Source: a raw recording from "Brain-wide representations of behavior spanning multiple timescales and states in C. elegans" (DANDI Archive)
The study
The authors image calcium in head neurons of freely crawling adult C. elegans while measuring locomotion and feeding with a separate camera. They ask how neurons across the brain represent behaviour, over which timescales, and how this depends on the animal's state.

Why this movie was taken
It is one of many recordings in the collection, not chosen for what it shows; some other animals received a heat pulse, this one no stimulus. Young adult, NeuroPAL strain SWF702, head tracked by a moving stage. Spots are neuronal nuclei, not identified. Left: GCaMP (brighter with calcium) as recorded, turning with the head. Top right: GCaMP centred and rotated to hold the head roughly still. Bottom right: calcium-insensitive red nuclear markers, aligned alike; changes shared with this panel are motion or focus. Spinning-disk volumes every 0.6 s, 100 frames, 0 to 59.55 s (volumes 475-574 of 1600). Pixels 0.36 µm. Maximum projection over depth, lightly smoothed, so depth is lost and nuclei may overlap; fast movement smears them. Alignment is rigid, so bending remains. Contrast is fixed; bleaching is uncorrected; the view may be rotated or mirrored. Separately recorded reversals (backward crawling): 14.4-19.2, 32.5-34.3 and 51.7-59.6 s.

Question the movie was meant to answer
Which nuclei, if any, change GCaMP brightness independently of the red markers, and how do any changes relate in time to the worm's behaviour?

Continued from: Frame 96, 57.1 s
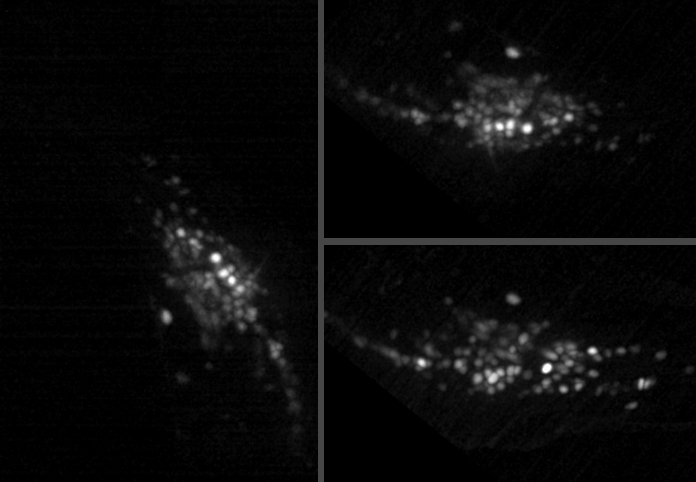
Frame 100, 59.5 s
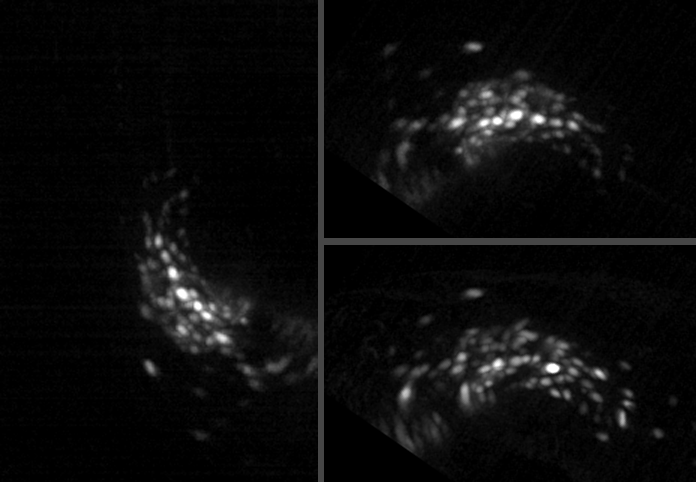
The worm folds its head and neck into a deep one-sided bend late in its third scored reversal. Bending builds gradually to 58.3 s, then deepens sharply; by 59.5 s nose and neck curl toward the same side. Strong contraction of head and neck muscles on that side probably drives it. It could begin a reorienting turn, as often follows reversals in other recordings, but the movie ends before forward crawling could confirm this.

The row of nuclei just behind the gap nucleus keeps brightening as the bend forms. The foremost already matches the gap nucleus at 58.3–58.9 s, and the hindmost of three climbs in each volume, while their red signals hold. The middle one gains red signal too in the last two volumes, so overlap contributes there. Calcium has therefore probably built up across this long reversal into the bend; whether these cells sustain backward crawling or prepare the turn cannot be separated here.

The inner posterior nucleus's place remains dim in the sharp volumes through 58.9 s, so there is no sign that it recovers while the worm moves backward. Its repeated falls near reversal onset remain the best candidate for a forward-linked change. The gap nucleus stays bright, still better explained by a slow state than by crawling direction.

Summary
The worm's head ganglia choose between forward and backward crawling while head and neck muscles bend the body; nuclear GCaMP gives a slightly delayed view of that activity. Between reversals the worm mostly crawled forward at 0.06–0.10 mm/s, swinging its head from side to side in cycles of roughly 5–8 s. Scored reversals occurred at 14.4–19.2, 32.5–34.3 and 51.7–59.6 s, and sharp head turns accompanied the end of the first two.

A posterior pair of nuclei was bright before the first reversal. The inner one began to fall at 13.8 s, just before onset, and its rear-edge partner followed. The rear-edge cell was nearly restored by 20.5 s, the inner one only by about 24 s. The inner nucleus was lost from view in the second reversal, was bright again by 35.5 s, and fell once more from 52.3 s. The nucleus beside the nerve-ring gap dimmed by about a third between 22 and 25 s, stayed low until about 31 s, and brightened again around the second reversal. In the third, longest reversal a row of nuclei just behind it brightened steadily from 54.1 s into a deep final bend.

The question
Yes: some nuclei change GCaMP without matching red changes. The inner posterior nucleus is the best candidate for a forward-linked cell: it lost signal at all three reversals and was bright in the forward runs around them. The first fall is the cleanest, losing about a third by 13.8 s with sharp focus, steady red and little change in its neighbours; smear or bending blurs the other two. This fits forward-active neurons such as AVB and RIB elsewhere [PMC8570696], but no cell is identified. The row behind the gap nucleus shows the opposite pattern in the third reversal only, rising over about 5 s while most of its red signal held; these are different cells from the pair. The gap nucleus brightened around the second reversal, yet followed neither crawling direction nor head swings consistently, and it sat at the display ceiling for much of the movie. Three reversals in a depth projection cannot settle these links.

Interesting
1. The posterior pair did not recover as a unit. After the 4.8 s reversal the rear-edge nucleus returned within about 1.3 s and the inner one in about 5 s; after the 1.8 s reversal the inner one was nearly restored in about 1.2 s and the partner stayed modest for several seconds. Recovery of the inner cell might depend on reversal length, and the rear-edge cell may also be active in turns, as RIB is elsewhere [PMC8570696]. Confidence is low, with two recoveries; tracking both in three dimensions across many reversals, with NeuroPAL identification, would test it.

2. The nose leads the head swing in forward crawling and trails it in reverse. Across the movie, nose deflection correlated positively with head rotation outside reversals (r about 0.5–0.6) and negatively during them (about −0.7), and two other animals gave the same sign change. Head bending thus appears to switch wave direction with locomotion. Confidence is fairly high for the pattern and low for its cause, because a trailing nose could be passive; head-muscle calcium imaging would separate these.

3. Nuclei behind the gap built up over seconds in the 8 s reversal but showed no such ramp in the 4.8 s one. They may sustain long reversals or prepare the following turn; in another unstimulated animal, nuclei near the gap also brightened late in a long reversal. Confidence is moderate for the rise and low for the role. Comparing many reversals of different length would test it.

4. The gap nucleus moved between two levels over seconds. Feeding does not explain this simply: pumping was 2.5–2.6 per second in the blocks spanning its fall and low period, 2.5–2.9 while it was high earlier, and slowed to 1.7 as it rose again. Confidence is low that any one state drives it; its red-normalised trace over all 1600 volumes, compared with speed and feeding, would test this.

